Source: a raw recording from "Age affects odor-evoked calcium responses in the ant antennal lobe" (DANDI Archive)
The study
The authors image the antennal lobe of living clonal raider ants (Ooceraea biroi) during odour stimulation and ask whether odour coding differs between young, nurse-like and older, forager-like workers. Odours are five general odorants and two alarm pheromones, at 3% or 48% in paraffin oil.

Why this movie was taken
It is one of many recordings in that collection, not selected for its content. A 20-day-old worker (clonal line B; ie1-DsRed, ObirOrco-QF2, 15xQUAS-GCaMP6s) receives 48% isopropanol, triggered from 2.4 to 7.4 s. Two-photon GCaMP6s reports calcium in Orco-positive olfactory sensory axons in the glomeruli. Right antennal lobe; up is lateral, right is anterior, though the picture may be rotated or mirrored. Top row: mean of 4 planes 25-70 µm deep; bottom: 4 planes 85-130 µm. Left: fluorescence, contrast fixed separately per row. Right: dF/F against the first 3 volumes (dark grey no change, brighter a rise, black a fall). 40 volumes, 1.21 s apart, 0-47.18 s; 0.385 µm per pixel. Only 8 of 33 planes are used. Planes are aligned in x and y only: depth motion can cause flicker or lobe-wide mottling, and bleaching slow dimming.

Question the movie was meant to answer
Does calcium in the antennal lobe change around isopropanol delivery, and if so where, when and for how long?

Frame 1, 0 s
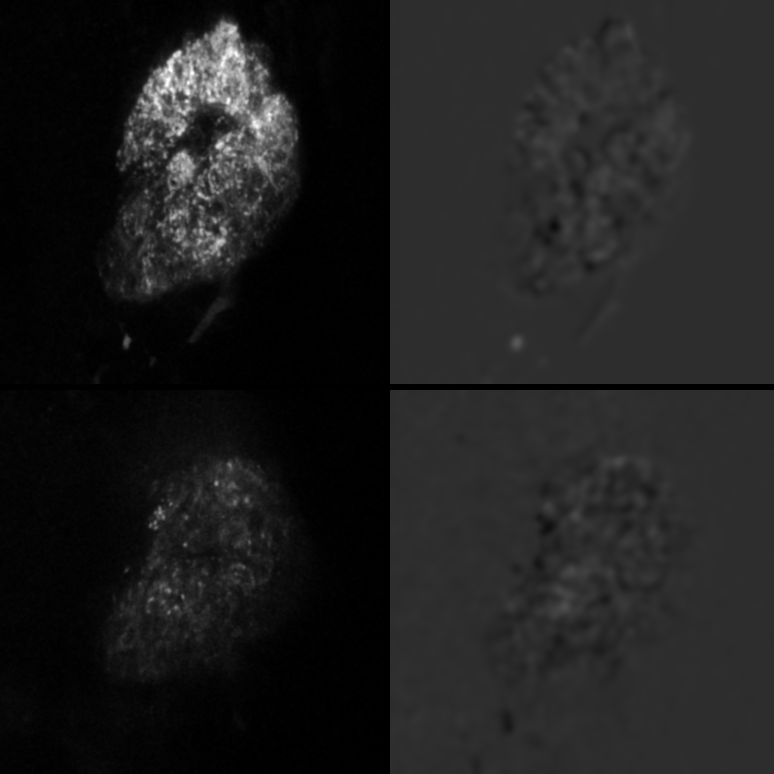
The right antennal lobe is the ant's first relay for smell, and it is at rest, about two seconds before isopropanol is due. Sensory neurons with cell bodies in the antenna send axons here. From other insects and ants, neurons sharing an odorant receptor are known to converge on the same glomerulus, and clonal raider ants have roughly 500 glomeruli. An odorant opens receptor-Orco channels in the antenna; spikes travel to the axon terminals, calcium enters, and GCaMP6s brightens. The signal here is therefore the lobe's sensory input, not the output of its projection neurons or local interneurons.

The terminals are packed into rounded, finely speckled glomeruli, with resting fluorescence strongest in the superficial planes, especially laterally. An unlabelled core among them is probably neuropil filled with neurites of other cells. The deeper planes look dimmer, which may reflect light scattering as well as fewer labelled axons.

No glomerulus stands out as active: dF/F shows only weak, fine mottling at both depths. Because this volume belongs to its own baseline, values near zero are expected, and small deviations probably reflect noise or slight motion. The test is whether isopropanol recruits particular glomeruli, and how long their calcium stays raised.

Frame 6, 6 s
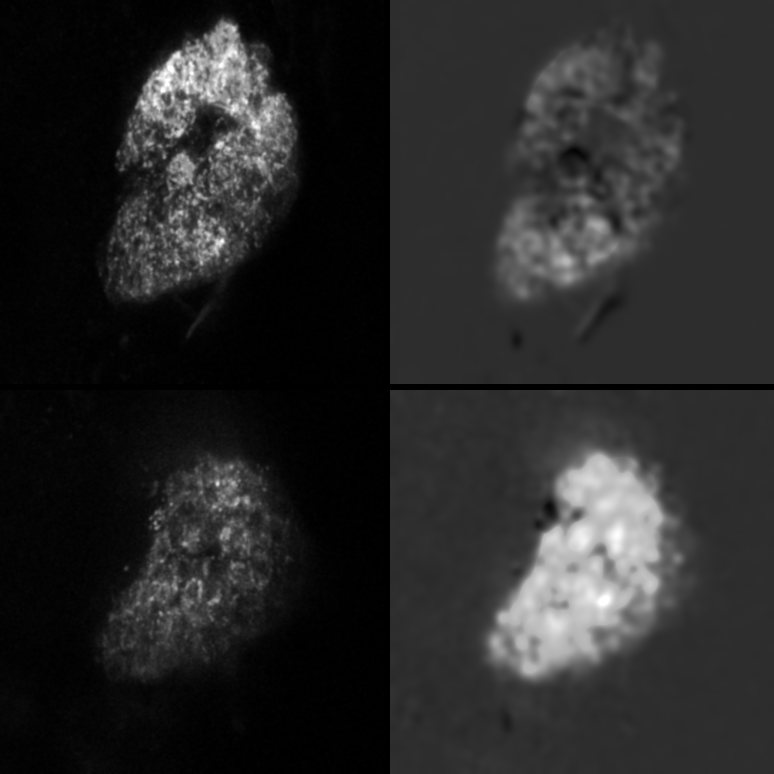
Isopropanol now appears to be driving sensory axons across much of the antennal lobe, in deep and superficial glomeruli alike. Deep terminals stay at baseline through 3.6 s, rise patchily by about 25% at 4.8 s, and have doubled their fluorescence by 6.0 s. The lag of one to two volumes after the trigger probably combines odour travel to the antenna with GCaMP6s's slow rise.

The superficial medial axons start about one volume later, but by 6.0 s they have gained roughly 50-100%, close to the deep ones. They look weaker because the dF/F map damps terminals that are dim at rest. The bright lateral axons gain only about 10-15%. Raw GCaMP signal rises deep in the lobe too, and ring-like glomeruli emerge there. Such rims suggest that terminals fill the glomerular periphery, as in honeybees.

At 48%, isopropanol probably recruits many receptor types. A superficial glomerulus beside the core dims along its edge, as does a strand outside the lobe, but both had dimmed by 3.6 s, before calcium rose anywhere, so a small depth shift explains them better than inhibition. The patchy, staged onset argues against motion alone.

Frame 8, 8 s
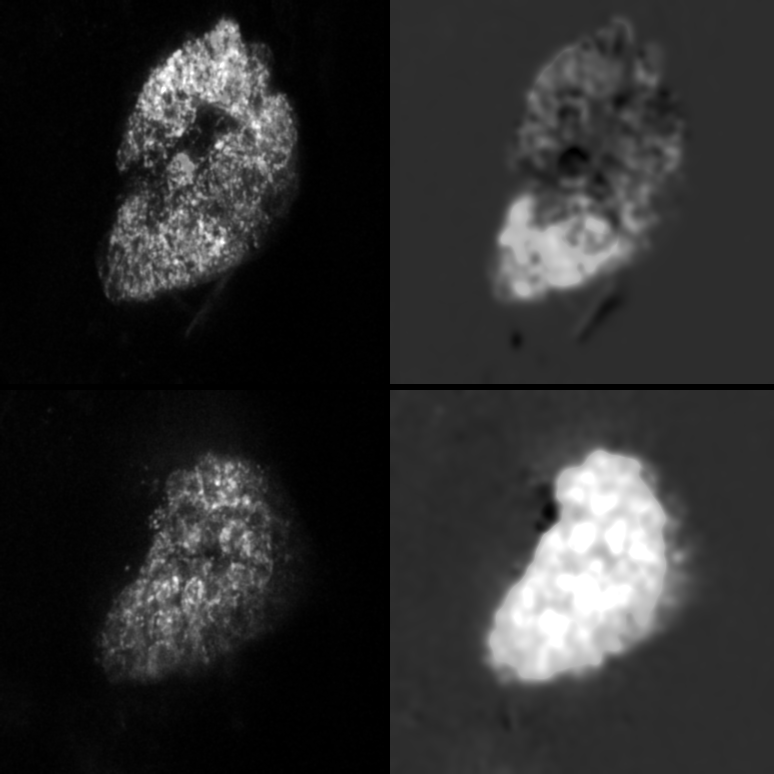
The sensory axons are still loading with calcium at 8.5 s, about a second after the isopropanol trigger ended. Receptor neurons probably keep firing on lingering odour, while slow GCaMP6s sums their spikes, so the end of delivery need not show at once.

Deep terminals climb steadily from 6.0 through 7.3 to 8.5 s, by which time their fluorescence has tripled, and the weak gaps between glomeruli fill in. The earliest strong glomeruli, including a pair lateral to the section's middle, remain among the highest, so the input is broad but graded.

Superficially, the medial terminals become a sharply bounded responding group, with a weaker rounded patch inside it. Those dim at rest have gained as much as the deep ones, while the lateral terminals just hold the small rise they had at 6.0 s. Neighbouring axons therefore differ in drive, probably because their receptors differ in isopropanol sensitivity.

The dark strand and the dimmed glomerulus beside the core change little as calcium climbs, so a steady depth offset may explain them but not the growing response.

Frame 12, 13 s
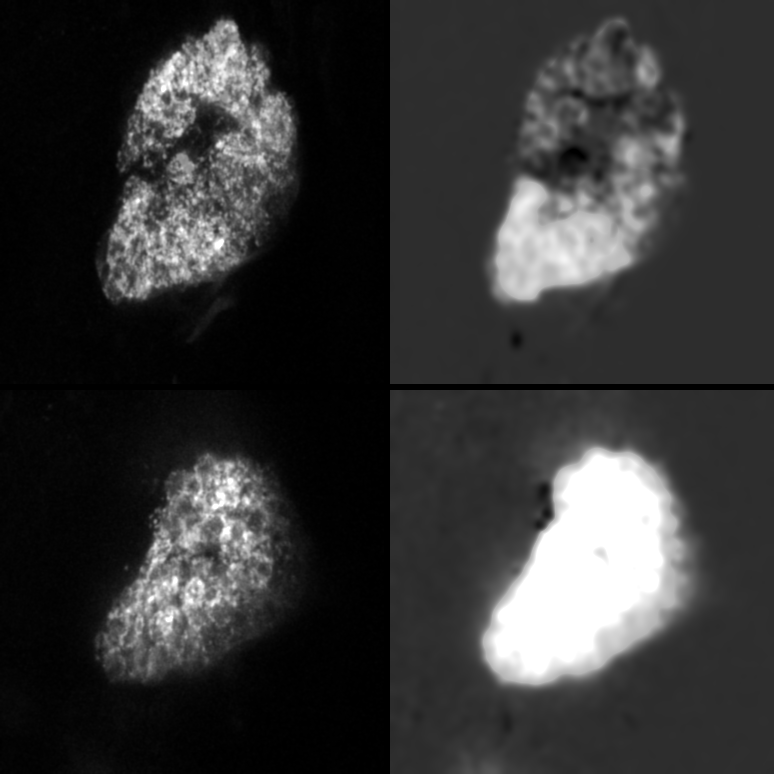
The sensory axons keep gaining calcium almost 6 s after the trigger ended, so the response far outlasts delivery. GCaMP6s decay alone would give a falling signal; continued rise implies ongoing calcium entry, probably from receptor neurons still exposed to lingering concentrated vapour, though slow calcium clearance could add to it.

Deep terminals climb through 9.7 and 10.9 s until most sit at the dF/F ceiling, hiding any grading. Raw GCaMP fluorescence, now about five times its resting level, still differs between glomeruli, and many show bright rims around darker centres, strengthening the case for peripheral terminals. Superficially, the medial glomeruli become more uniform as the weaker patch and gaps fill in, so those axons were slow rather than silent. Their dimmest, posteromedial members have also risen about fivefold.

The anterior side has been climbing slowly too, from about 15% above baseline at 6.0 s to 50% at 13.3 s, whereas lateral axons hold at 10-20%. The strand outside the lobe regains its baseline brightness at 13.3 s, suggesting a depth shift back toward the starting planes. The steady climb before that shift is better explained by calcium.

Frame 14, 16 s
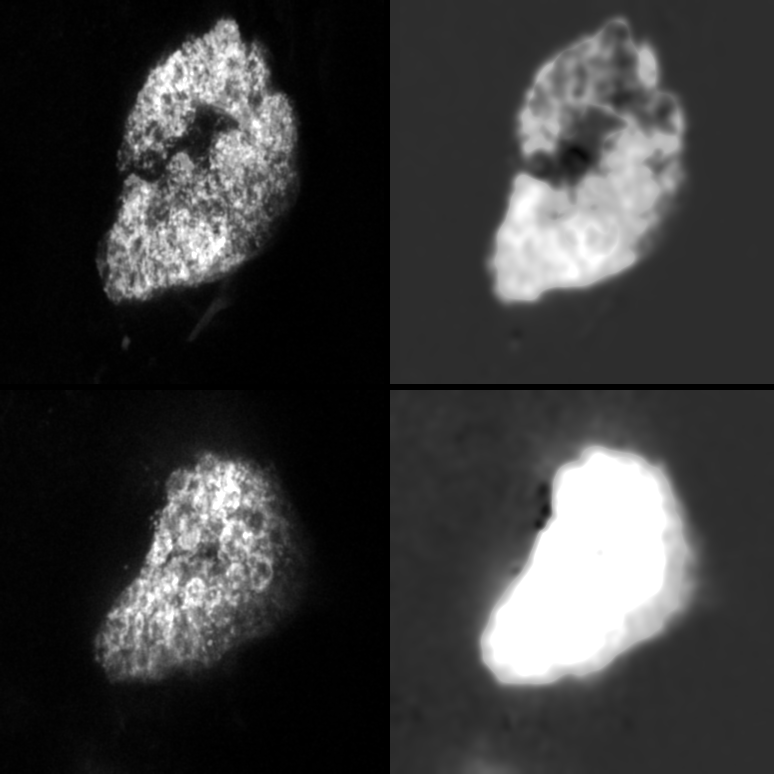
The sensory axons take on a second surge of calcium, almost 9 s after the trigger ended, that lifts nearly the whole antennal lobe. Deep raw fluorescence rises faster again from 13.3 to 14.5 s, then slows to reach about six times rest at 15.7 s, although saturated dF/F hides this. The superficial anterior side doubles its fluorescence and joins the medial group in one broad territory; axons just medial to the core gain about half. Posterolateral terminals rise by about 75%, and even lateral ones by 30-40%. Some glomeruli gain far more than others, so this is not a uniform brightening. A fresh wave of vapour, less sensitive receptor neurons integrating slowly, or spread of excitation within the lobe could each cause it.

Depth motion contributes less than the flickering structures outside the lobe suggest. The strand stays at its baseline brightness from 13.3 to 15.7 s and the lateral tissue keeps its fine texture, so these volumes probably sample nearly the starting planes while the signal climbs.

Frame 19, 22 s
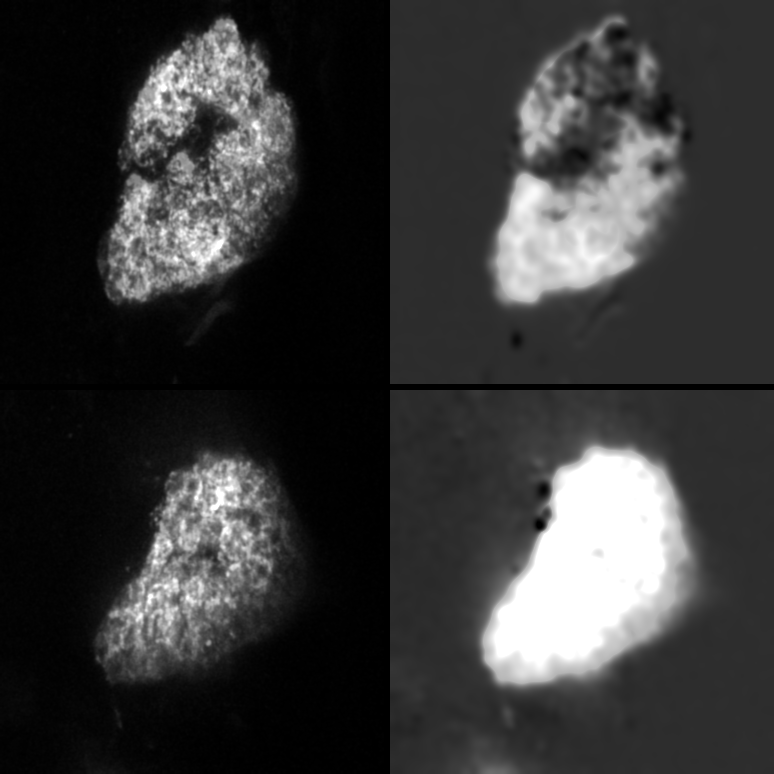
The sensory axons have passed their calcium peak and begun a slow recovery, more than 14 s after the isopropanol trigger ended. Deep GCaMP6s fluorescence dims gradually from about 17 s and by 22 s is down by about a sixth. Its dF/F is still mostly at the ceiling, but tiny gaps open and the weaker anterior edge retreats. This is far slower than the few seconds expected from indicator decay alone, so weakening receptor drive from residual vapour, or slow calcium clearance, probably sustains the signal.

Superficially, the medial terminals stay clearly raised and ease only slightly, while the anterior territory becomes ragged. Posterolateral terminals hold most of their rise. Lateral axons lose about half of their smaller gain and on average remain above baseline, but patches at the anterolateral edge dip below it. Bleaching or depth drift could account for those patches.

A small structure outside the lobe flips between the two depth sets from volume to volume, so depth is jittering. The decline across several volumes does not follow those flips. It is also steeper than the few percent that the same ant's lobe lost over these seconds in a trial with ethanol, so bleaching alone does not explain it.

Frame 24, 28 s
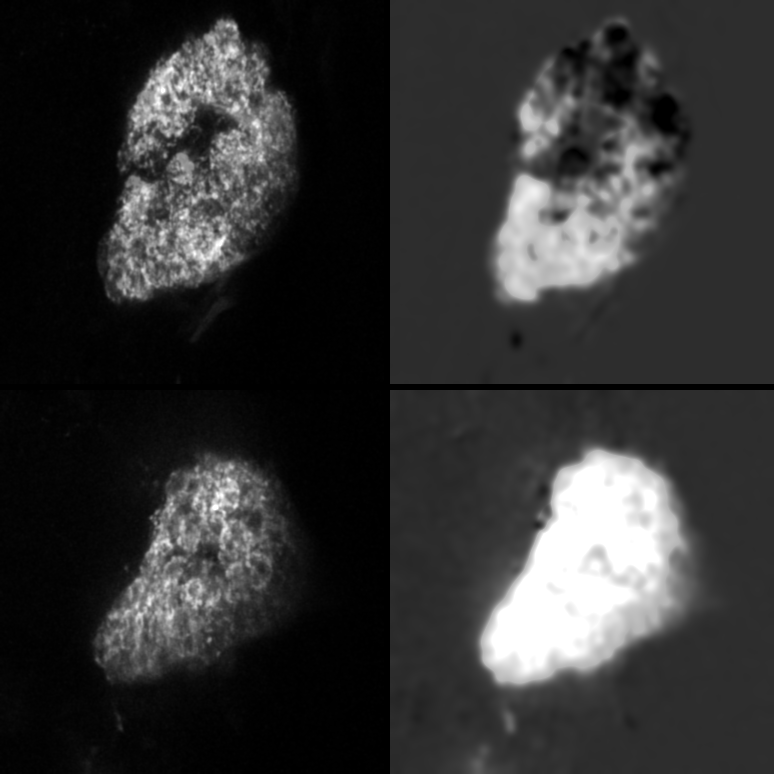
The sensory axons are recovering slowly and unevenly, about 20 s after the isopropanol trigger ended. Superficially, the anterior territory, which rose slowly, fades sooner than the medial group: from 23 s its GCaMP6s dF/F breaks into islands, and by 28 s it keeps under half of its peak rise. The medial terminals keep about 60% or more and stay well above baseline, with small pits opening by 28 s. This order fits residual vapour falling below what less sensitive receptor neurons need while better-tuned ones keep firing, though a small response would also fade from view sooner.

Deep calcium is falling too: raw fluorescence dims, and from 25 s dF/F drops below the ceiling near the section's middle and along its anterior side, showing grading again. Ring-like glomeruli stand out in the deep planes despite this dimming, so how sharp the rims look depends partly on depth as well as calcium.

Lateral axons lose the rest of their small rise and reach baseline, and anterolateral ones pass slightly below it. Bleaching probably contributes, and the patchiness allows for depth drift, so suppression need not be involved.

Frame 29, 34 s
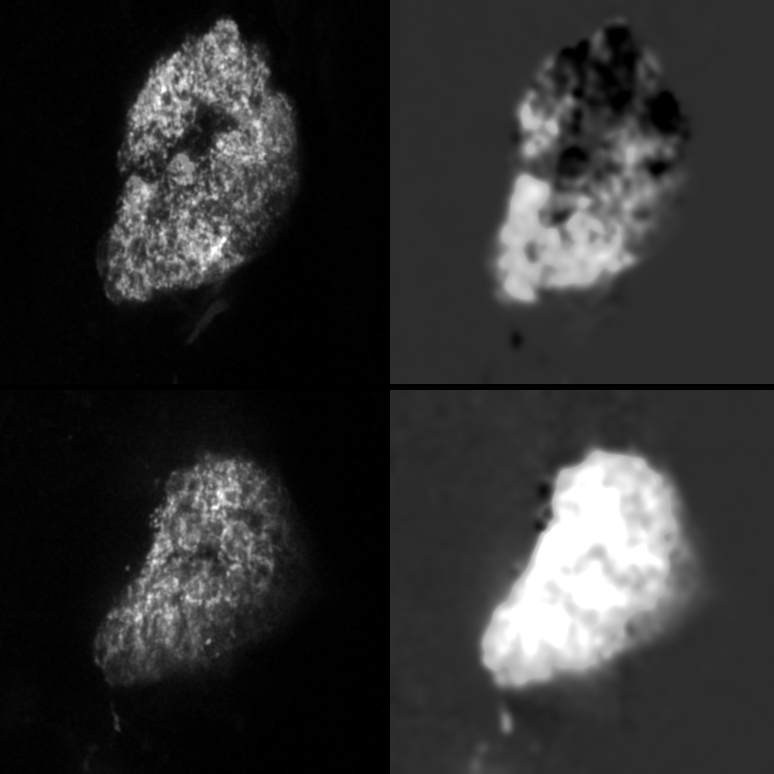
Calcium recovery in the sensory axons nearly stalls between 28 and 33 s, then resumes, about 26 s after the isopropanol trigger ended. Deep GCaMP6s fluorescence changes little from 29 to 31.5 s before falling again, and the superficial mean even edges up until 33 s. The pause is also seen superficially between 30 and 33 s, when the strand outside the lobe keeps its baseline brightness, so depth jitter is a poor explanation. Renewed receptor drive from uneven residual vapour is possible, but the change is small.

Differences between glomeruli re-emerge. Deep dF/F falls below the ceiling from the anterior and medial edges inward, and weak patches near the section's middle widen and join, while terminals toward the posterior side remain at the ceiling. Superficially, the medial group splits into glomerulus-sized patches: its posterior strip stays strong, while pits and gaps grow between it and its anterior neighbours. This uneven loss suggests receptor populations recovering at different rates.

Lateral axons share the pause, returning briefly to baseline near 33 s before slipping just below it. Anterolateral patches stay lower, within what bleaching could cause.

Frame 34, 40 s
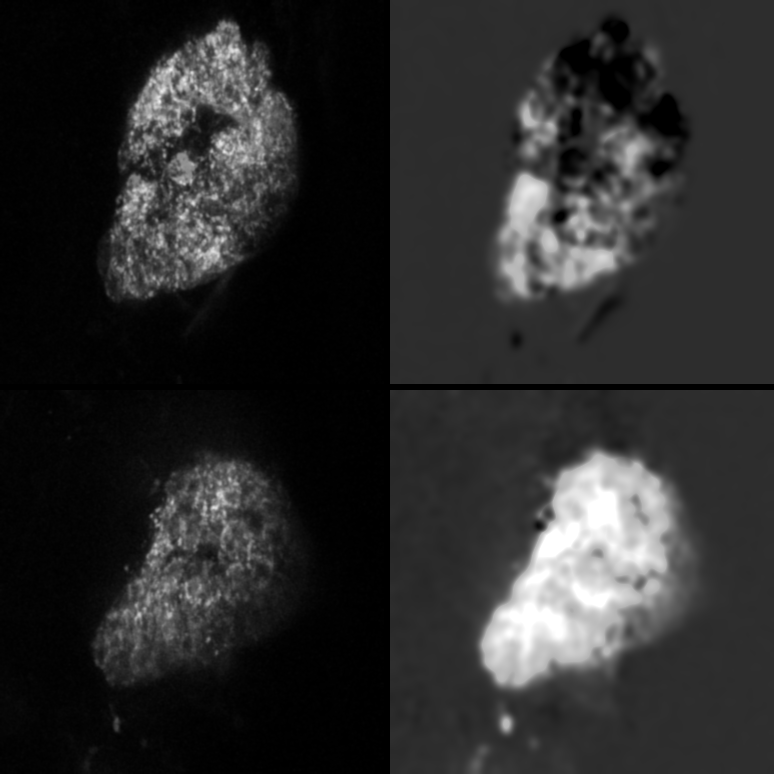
The sensory axons keep unloading calcium, yet about 33 s after the isopropanol trigger ended most deep terminals are still well above baseline, with fluorescence averaging almost three times rest. Deep GCaMP6s dF/F leaves the display ceiling over much of the section, so grading is visible again. The highest values shrink to patches toward the posterior side, around the section's middle and medially. Along the anterior side, small pits open at 38 s and multiply by 40 s, some approaching baseline. These axons probably had weaker drive, or clear calcium sooner.

Superficially, the medial group breaks up further. Its posterior strip stays strongest, but pits now cut into its medial end, and the anterior territory is down to islands. Lateral and anterolateral dark patches enlarge and merge, yet on average these axons are only about 10-20% below baseline. The same ant's whole lobe dims about as much by this time in a trial with ethanol, so bleaching could account for it without suppression.

Depth still jitters: the strand outside the lobe looks alike at 34 and 38 s, and again at 36 and 40 s. Deep signal falls within both matched pairs, so the decline is not just jitter, although bleaching may steepen it.

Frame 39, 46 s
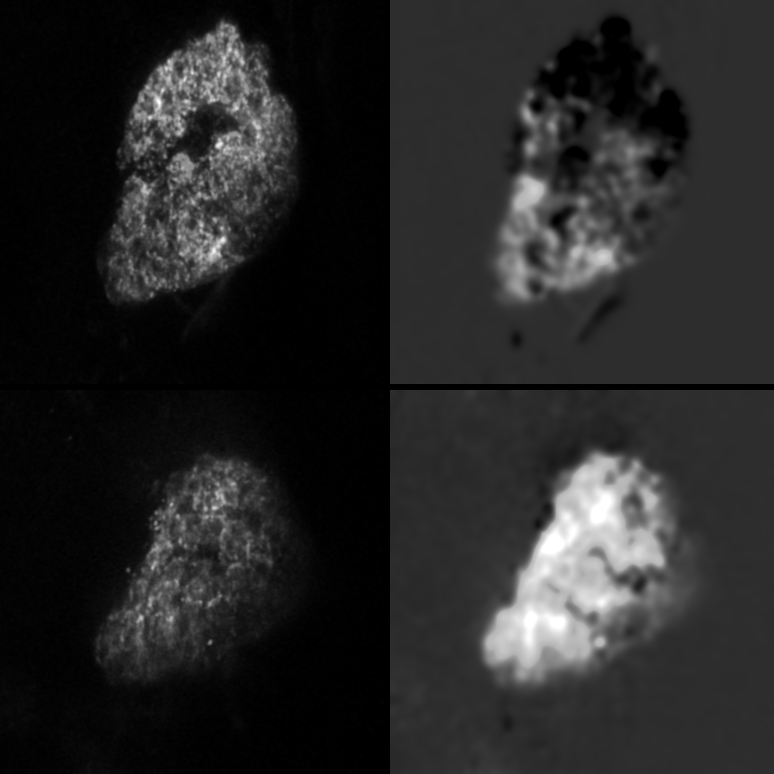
The sensory axons are still clearing calcium slowly, and about 39 s after the isopropanol trigger ended many have not returned to rest; deep terminals average about twice their resting fluorescence. Deep GCaMP6s dF/F now reaches the ceiling only in small patches near the section's middle, along the posterior side and medially. Pits on the anterior side widen and join into branching clefts, and the anteromedial corner sinks toward baseline. Tissue in these low areas was at least as bright at rest as its neighbours but took up less calcium at the peak, so it probably holds terminals with weaker drive rather than too few labelled ones. Recovery is far slower than the rise, consistent with lingering vapour or slow calcium clearance.

Superficially, the medial group dims and its posterior strip shrinks to a spot in dF/F, though those dim terminals are still two to three times above rest. Part of the shrinkage follows depth jitter: the strip looks smaller at 42 and 46 s than at 44 and 45 s. It still weakens between 42 and 46 s, and the deep clefts widen between the well-matched 44 and 45 s volumes, so calcium probably is falling, with bleaching adding to it. Lateral axons remain about 20% below baseline.

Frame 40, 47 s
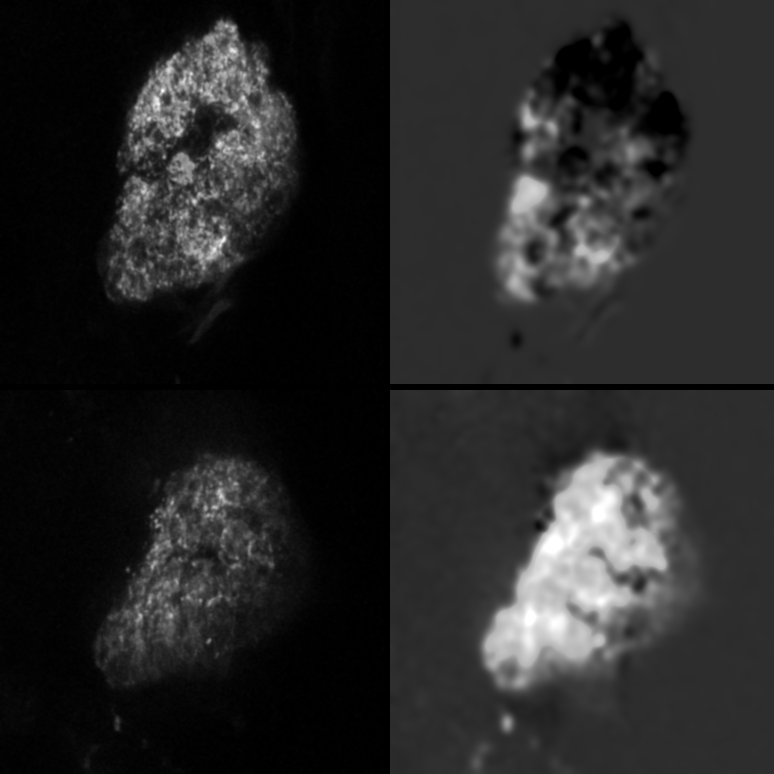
The sensory axons have not returned to rest when the recording ends, almost 40 s after the isopropanol trigger ended. Deep terminals remain well above baseline along the posterior side and through the section's middle, and the section as a whole still shines about twice as brightly as at rest, so the response outlasts delivery many times over, probably through lingering vapour, slow calcium clearance, or both.

The last 1.2 s adds little reliable calcium change. Superficially, the spot left of the posterior strip strengthens while neighbouring terminals weaken, and a ring with a dim centre appears at the deep posteromedial tip. In the same volume the strand outside the lobe brightens and small structures appear beside the deep planes, so a depth shift explains these changes better than renewed firing or sudden recovery.

The strand is now near its baseline brightness, yet lateral and anterolateral axons stay about 20% below theirs, which weakens depth drift as the explanation. Bleaching is enough: by this time the same ant's lobe, given ethanol, has dimmed by about as much throughout. Suppression is therefore not needed to explain these axons.

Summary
Orco-positive sensory neurons carry odour information from the antenna to the glomeruli, where spikes let calcium into their axon terminals and GCaMP6s brightens. The movie therefore shows input to the antennal lobe, not its output. The axons rested until 3.6 s. Patchy deep calcium rises began by 4.8 s, during isopropanol delivery (2.4-7.4 s), and covered nearly the whole deep section by 6.0 s. Superficial medial terminals followed about one volume later, formed a sharply bounded group by 8.5 s, and where dim at rest rose as steeply as the deep ones. Calcium kept rising after delivery ended. A second surge at 13-16 s lifted nearly the whole lobe, including the anterior superficial side, which had climbed slowly since 6 s, and more weakly the lateral axons. Deep fluorescence peaked at 15.7 s, about six times rest, and took until about 33 s to lose half of its rise, with a brief stall near 28-33 s. The anterior superficial territory broke up from 23 s, while medial terminals and deep posterior and central glomeruli held calcium longer. Many remained raised at 47 s. Lingering vapour, slow calcium clearance, or both probably sustained the response.

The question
Yes: calcium rises around isopropanol delivery, with onset between 3.6 and 6.0 s. Deep glomeruli respond broadly and superficial medial ones comparably in proportion to rest, although the dF/F map damps dim terminals and makes them look weaker (13 s frame). Lateral superficial axons gain 10-20%, then 30-40% at the peak, and end about 20% below baseline. The response outlasts delivery by almost 40 s, and its end is not recorded (40 and 47 s frames). Deep dF/F saturates, but raw fluorescence shows the peak and grading; 8 of 33 planes cannot give a full glomerular map. Isopropanol, rather than airflow or paraffin oil, is the likely cause: the same ant given 48% ethanol shows no broad rise, only slow dimming of about 20%, while isopropanol raises calcium in another trial of this ant and in two other ants. There is still no solvent-only trial here.

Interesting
1. Terminals stay loaded far longer than GCaMP6s decay predicts, and this response is unusually strong. This ant's other isopropanol trial raises deep fluorescence by only about 75%, peaks near 11-12 s and returns to baseline by about 40 s. Extra vapour, altered receptor neurons or a changed brain state could explain the difference. I am confident of the difference, but not of its cause. A photoionisation detector at the antenna and antennal recordings would separate these.

2. The second surge at 13-16 s begins about 6 s after delivery ends, and this ant's other isopropanol trial lacks it. A late wave of odour or spread of excitation could drive it. Depth shift is unlikely to be the whole cause, because structures outside the lobe match baseline while calcium climbs. Confidence that the surge is real is moderate to high; confidence in any cause is low. Repeated trials with odour monitoring and blockers of transmission within the lobe would test it.

3. Lateral and anterolateral axons rise modestly, then end below baseline while others stay raised. The final dimming matches that of the ethanol trial, so bleaching suffices and suppression is unsupported. Confidence is moderate. A calcium-insensitive label in the same axons would settle it.

